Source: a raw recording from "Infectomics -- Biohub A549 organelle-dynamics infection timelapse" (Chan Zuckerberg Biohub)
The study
A collection of live imaging of organelles in A549 human lung adenocarcinoma cells, uninfected or infected with a flavivirus, on the Mantis label-free and light-sheet microscope. With this marker, 45 dengue fields (five wells) and 9 uninfected fields (one well) were filmed. Fields of one well can overlap, so they are not independent replicates.

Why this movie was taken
It is one field of the dengue condition (MOI 5), not chosen for what it shows. Left: fluorescence, green = TOMM20 (mitochondria), magenta = pAL40 (viral infection reporter). The record does not detail pAL40's design; from general knowledge, flavivirus sensors of this kind are anchored in the endoplasmic reticulum and move into the nucleus when cut by the viral protease. Right: label-free phase of the same field, one plane. 67 frames, 30 min apart, from 4 to 37 h after infection (taking the archive's 'hours post perturbation' as the first frame); 0.227 µm per pixel. Fluorescence is a projection that may miss part of the cells' depth, shown with fixed contrast and gamma 0.7; the brightest parts can saturate. Bleaching, drift and focus are uncorrected.

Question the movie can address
Do reporter location, mitochondria and cell appearance change over the recording, and if so when and in which cells?

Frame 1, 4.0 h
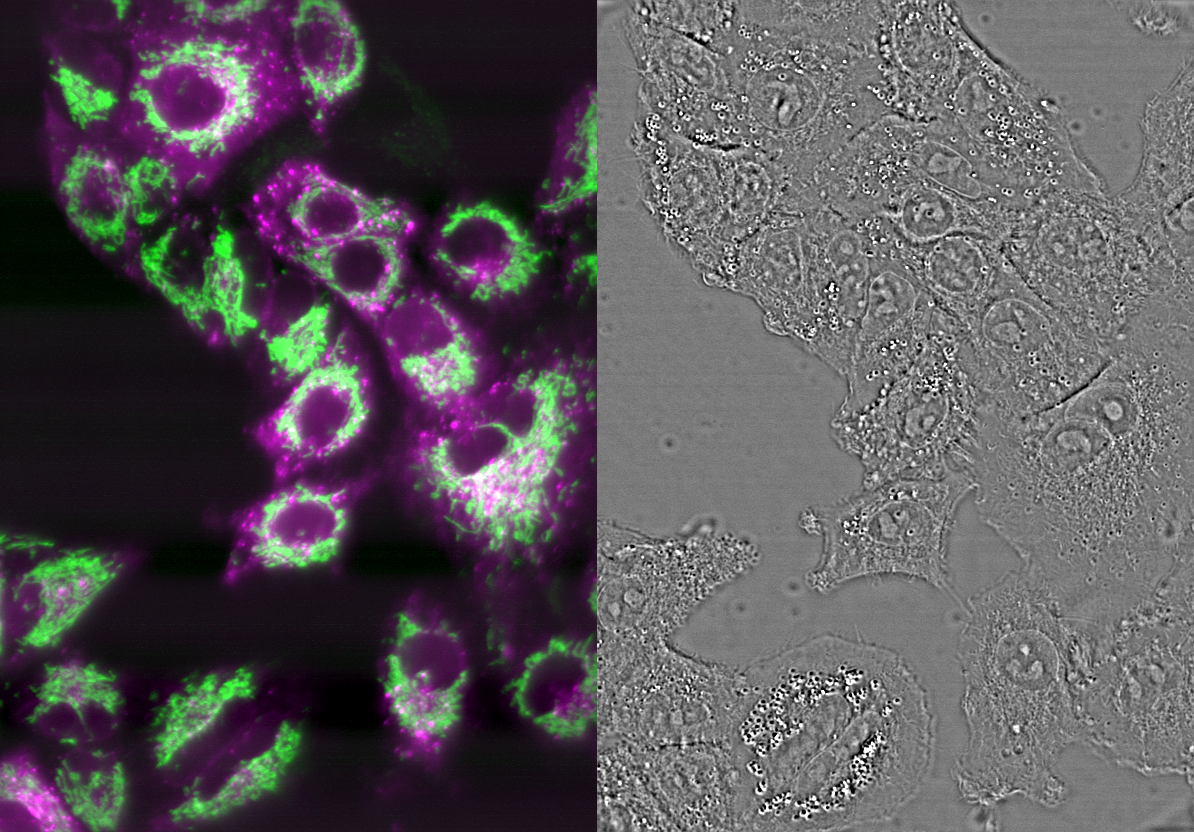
These A549 cells, a lung epithelial cancer line, grow as flat, adherent patches, and the movie asks how dengue virus reorganises them. In other work, dengue enters by endocytosis and its RNA is translated at the endoplasmic reticulum (ER), where the NS2B-NS3 protease cuts the viral polyprotein and replication compartments form from ER membrane. If pAL40 works as sensors of this kind usually do (e.g. PMC9640912), that protease would release it from the ER into the nucleus, so nuclear gain would report viral translation rather than entry. TOMM20, an outer-membrane import receptor, shows mitochondrial shape and placement.

At 4 h the cells look healthy: they are spread, with lamellar edges, smooth nuclear outlines and distinct nucleoli. Mitochondria form dense perinuclear networks, with separate filaments visible in the large, apparently binucleate cell. pAL40 lies mostly in the cytoplasm as haze and puncta, at levels that differ between cells, probably from uneven expression. Several nuclei carry a weak signal, which may be ER above or below them in the projection, so it is a baseline rather than evidence of cleavage. Refractile granules, probably lipid droplets or vesicles, crowd some cells, notably around two elongated nuclei that probably belong to a pair of tightly apposed cells, each with its mitochondria on its outer side. No cell yet shows clear reporter activation or damage, though infection may already be under way.

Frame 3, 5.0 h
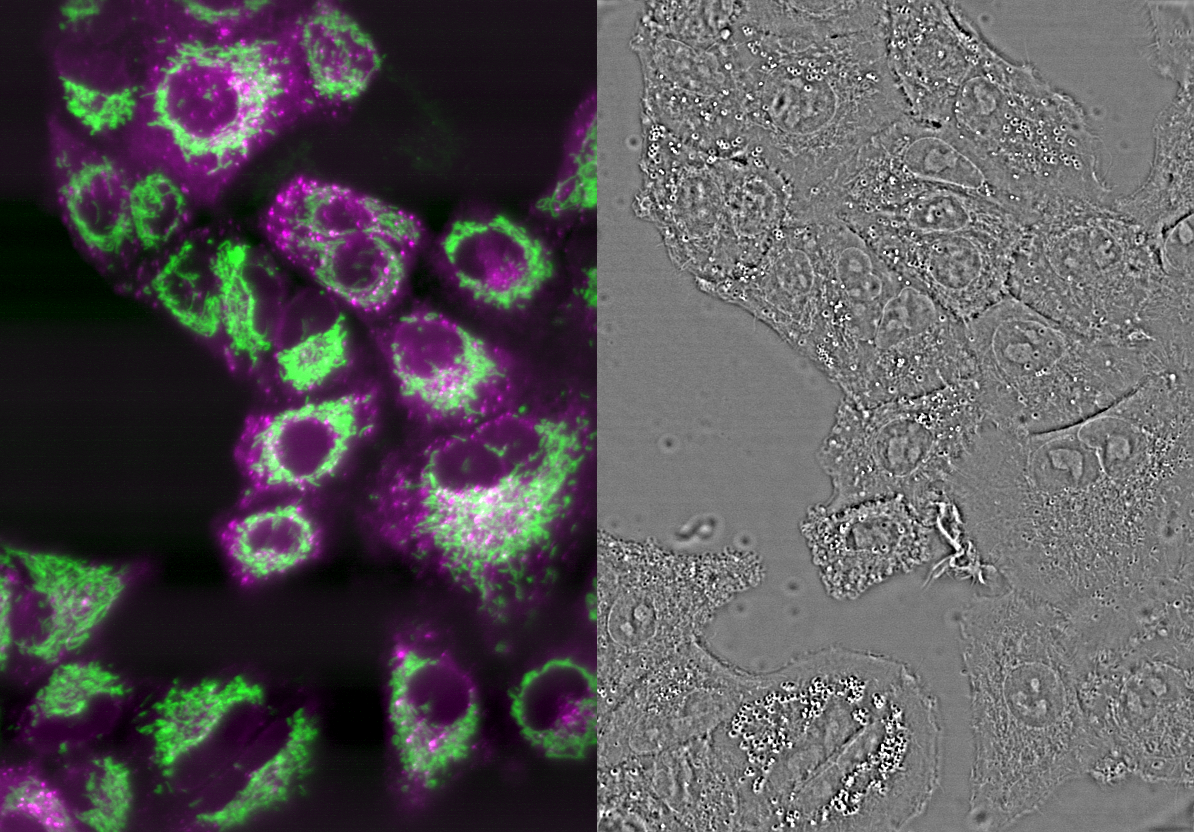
The cells are still remodelling and moving, with no sign that viral protease has released the reporter. The clearest change is in the small cell bridging the gap between patches: it pulls in its pointed corners by 4.5 h and is compact and granular by 5 h. Its mitochondria tighten into a smaller ring around the nucleus, still attached and organised. Actomyosin contraction as it loses adhesions would explain this. The refractile, tangled folds now between it and the large binucleate cell are probably membrane ruffles or retraction fibres. With no blebbing or mitochondrial fragmentation, motility is a better reading than death, and infection need not be involved.

Elsewhere, the binucleate cell's two nuclei come to lie side by side as its mitochondrial mass shifts, and filaments cross over some nuclei in the neighbouring punctate pair. pAL40 remains in cytoplasmic haze and puncta, and no nucleus shows a clear sustained gain. That fits early infection or none, since polyprotein would still have to accumulate.

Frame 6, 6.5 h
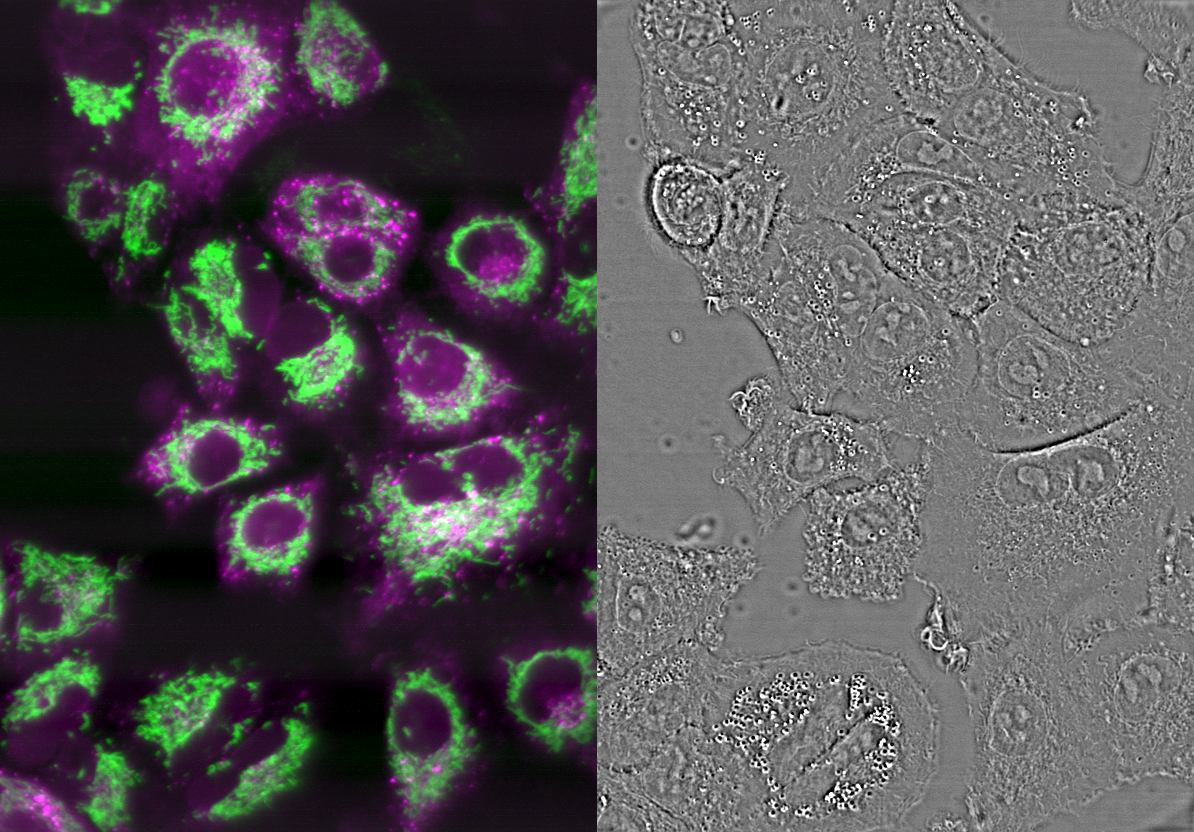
The edge cells are going through cycles of contraction and respreading, which strengthens the motility reading of the small bridging cell. It extends a corner by 5.5 h and is broader and flatter by 6.5 h, its mitochondria again an open ring around the nucleus, so its earlier contraction was reversible. The cell next to it in the patch does the same slightly later: it draws its mitochondria into a compact ring at 5.5-6 h, then spreads by 6.5 h, with pointed extensions and a ruffled lobe toward open space. Local actin assembly and adhesion turnover probably drive this.

At the patch's outer edge, one of two neighbouring cells rounds up sharply between 6 and 6.5 h, and its TOMM20 signal shrinks and looks weaker, perhaps partly because it has left the well-imaged depth. Mitotic entry, detachment or early death could each explain this; no condensed chromosomes or blebs decide it.

pAL40 still shows no sustained nuclear gain beyond baseline, so there is no evidence yet of protease activity.

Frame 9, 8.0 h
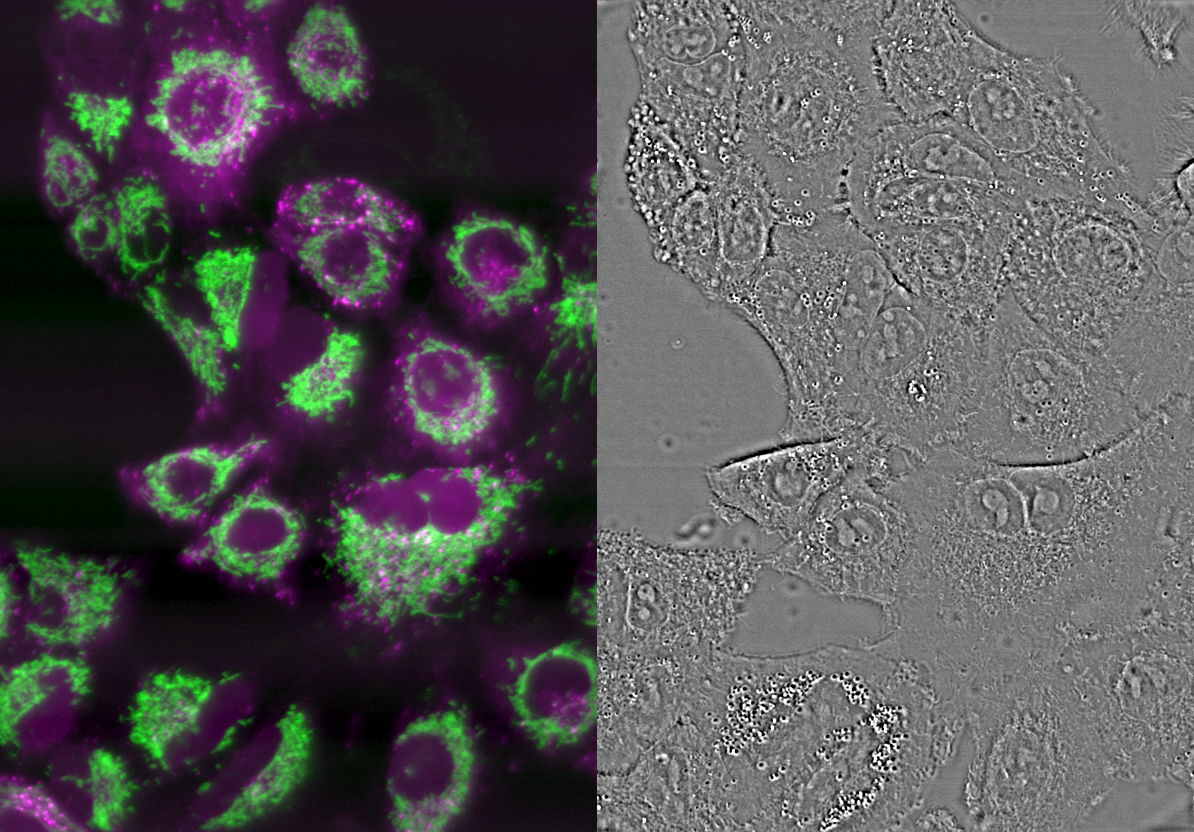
The rounded edge cell was dividing, which settles the earlier uncertainty in favour of mitosis rather than death. It is still a refractile sphere at 7 h; by 7.5 h two blebbing cells lie in its place, and by 8 h both are flattening, each with its own nucleus and small mitochondrial network. Rounding to separation took about an hour or slightly more, and the blebs probably reflect cortical contraction during cytokinesis and respreading. Any infection present did not block this division.

The two motile cells flatten against each other and the patch, and spreading lamellae narrow the gap to an enclosed opening as the tangled folds disappear.

pAL40 now fills the binucleate cell's two nuclei more evenly and somewhat more strongly than at 6.5 h, and a few other nuclei look slightly brighter. Early protease release could do this, but so could clearer nuclear outlines as mitochondria move off them, so it remains a candidate. Mitochondria stay filamentous, with no widespread collapse.

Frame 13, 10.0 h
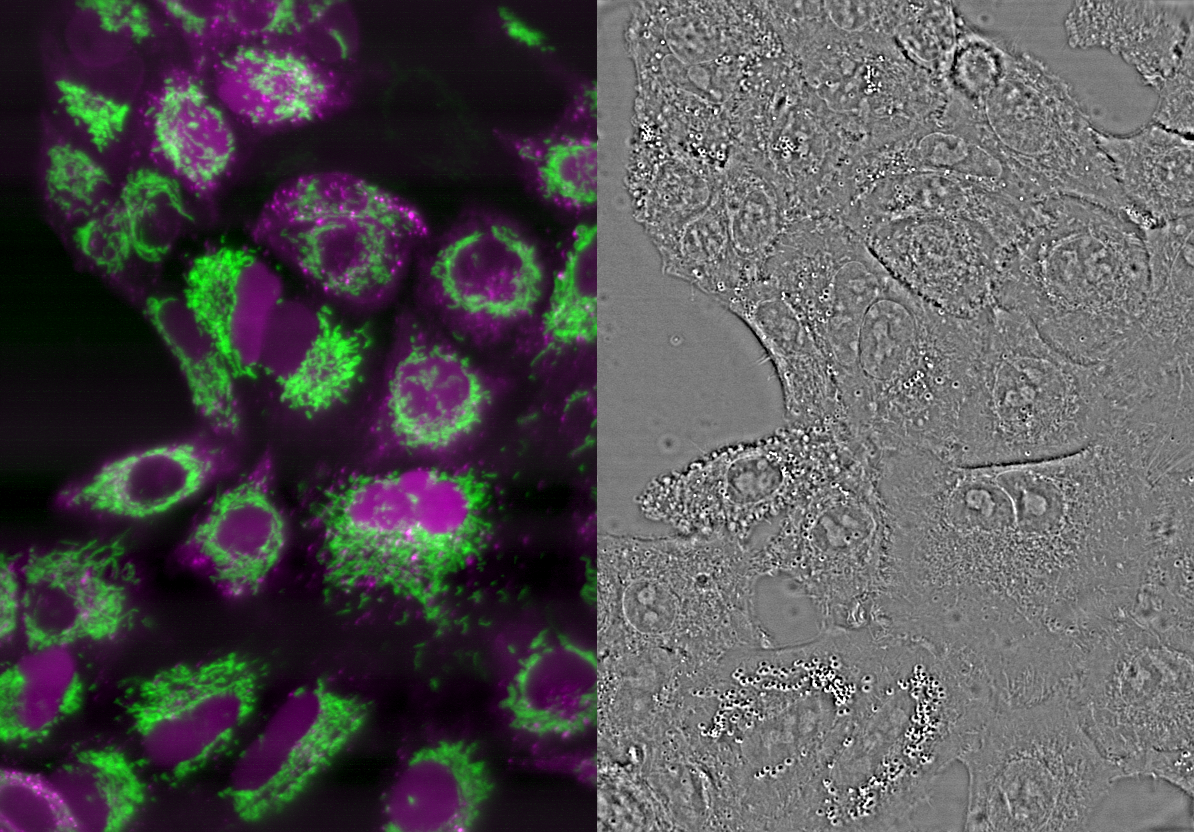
Two neighbours near the patch's outer edge enter mitosis almost together, so much of the culture's activity is still normal proliferation. Both are flat at 8 h and refractile spheres ringed by retraction fibres at 8.5 h. By 9 h the larger, pAL40-rich cell has become two daughters that respread with filamentous mitochondria, and by 9.5-10 h smooth pAL40 begins to show in their nuclei. The smaller becomes two rounded bodies, probably daughters; one is still round at 10 h with little TOMM20 signal, perhaps above the imaged depth.

The binucleate cell now makes a stronger case for reporter release: its nuclei gain more than half again in pAL40 between 8 and 10 h without dividing, while its mitochondria stay filamentous. Smaller gains appear in a few other undivided nuclei, including a long nucleus beside the open gap. In the new daughters, recent nuclear reassembly and compact shape complicate the reading. Early protease activity is plausible, but rising reporter expression could contribute.

The bridging cell stays spread around an open mitochondrial ring. It is its neighbour at the open edge that turns granular at 8.5 h, flattens by 9 h and turns granular again at 10 h, another reversible contraction, as lamellae further close the gap.

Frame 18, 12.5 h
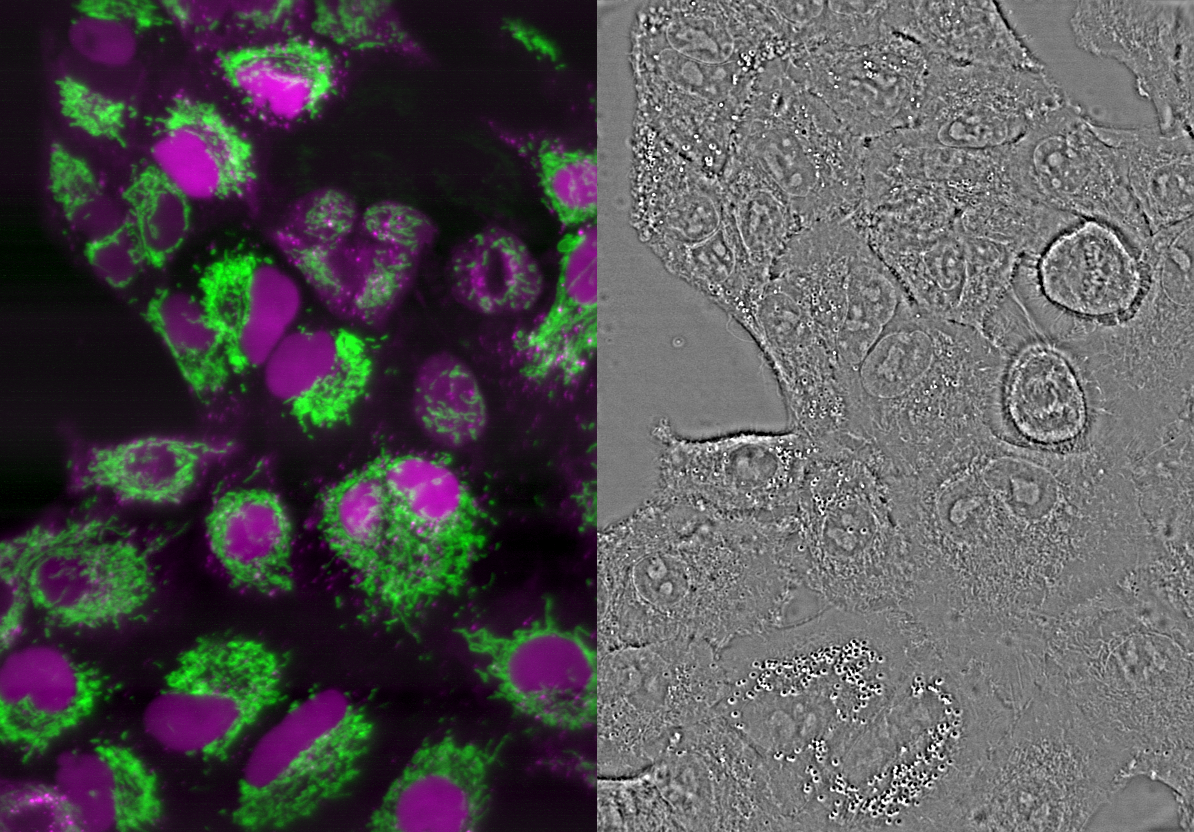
Reporter release now looks likelier and extends beyond the binucleate cell. The two daughters of the pAL40-rich cell that divided at 8.5-9 h fill their nuclei progressively from about 10 h, nearly doubling by 12.5 h and ending brighter than most neighbours. The gain outlasts nuclear reassembly by more than 2 h, so rebuilding alone is a poor explanation, although their high expression may make them conspicuous. Undivided cells follow: two with long nuclei beside the open gap and several near the lower edge brighten too. Mitochondria shift off some nuclei, improving their visibility, but sustained filling fits viral protease freeing reporter from the ER. The binucleate cell's nuclei gain further, and mitochondria remain filamentous, so any early translation has not visibly disrupted them.

Proliferation continues. Both cells of the punctate pair divide, one around 10.5-11 h and the other around 12 h, leaving a cluster of four; a low-signal neighbour rounds at 11 h and is two respreading daughters by 11.5 h. At 12.5 h two more cells are spheres with retraction fibres. One had a brightening nucleus at 12 h, and its pAL40 is now dimmer and dispersed, as expected if nuclear envelope breakdown releases soluble reporter. Nuclear signal may therefore drop in mitosis without reversing infection, and it does not preclude mitotic entry.

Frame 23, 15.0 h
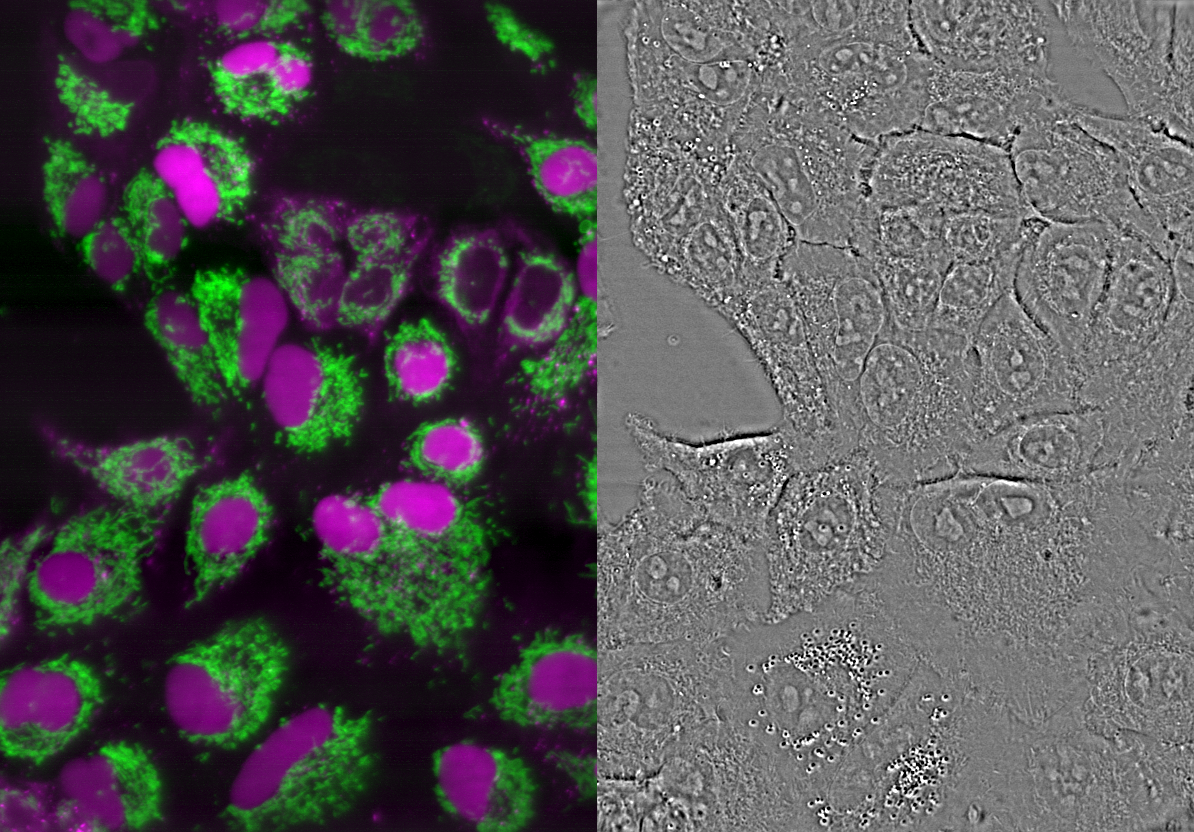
The two dividing cells give the clearest evidence yet for a switch in reporter state, because their daughters differ. Both spheres have divided by 13 h. The pair from the cell whose nucleus had been brightening already has strong nuclear pAL40, while the other pair keeps dark nuclei ringed by mitochondria, with pAL40 in the cytoplasm. A second contrast comes from two cells that round near the lower edge at 13 h. One regains nuclear signal by 13.5-14 h; the other, a pAL40-rich cell in the lower corner, leaves two daughters whose nuclei stay dark among bright cytoplasmic puncta. Rebuilding a nucleus therefore does not by itself fill it, even when reporter is abundant. Reporter freed before mitosis was probably re-imported as the envelopes reformed. The cluster of four also remains unactivated.

The binucleate cell's nuclei brighten further, peaking at about 13.5-14 h, as its mitochondria withdraw to one side and expose them. The two bright upper-patch nuclei become indented or bilobed by 15 h, possibly pressed by cytoplasmic organelles; an infection link is unproven. Mitochondria show no widespread collapse, so probable protease activity precedes obvious damage.

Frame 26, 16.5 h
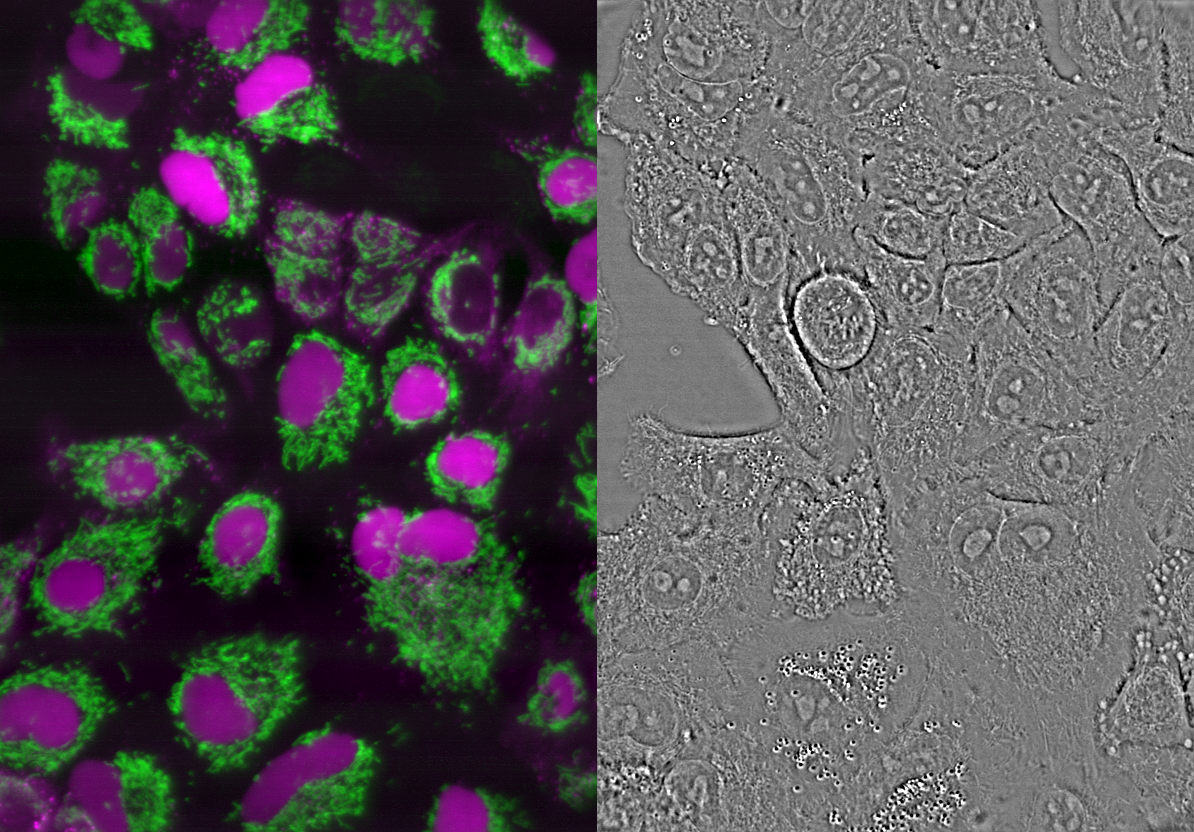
Cells with nuclear pAL40 continue to divide, so probable viral protease activity has not stopped their cell cycle. The cell with the long reporter-filled nucleus beside the open gap stays flat until 16 h, then rounds into a sphere by 16.5 h. Its nuclear signal disperses as the envelope presumably breaks down, and its mitochondria break into short clumps pushed toward the periphery, as expected in mitosis rather than from viral damage. A cell at the field's lower side edge is further along: it is round with diffuse pAL40 at 16 h, and by 16.5 h a blebbing, respreading cell, probably its daughter, has a small reporter-positive nucleus, which suggests rapid re-import.

The cluster of four stays unactivated. One of the paired dark nuclei nearby and one small gap-edge nucleus look slightly brighter, but overlying mitochondria make both only candidates.

The two bright upper-patch nuclei regain smoother outlines by 16.5 h, so their earlier indentations were reversible deformation, not progressive injury. The binucleate cell keeps bright nuclei and an extensive mitochondrial network.

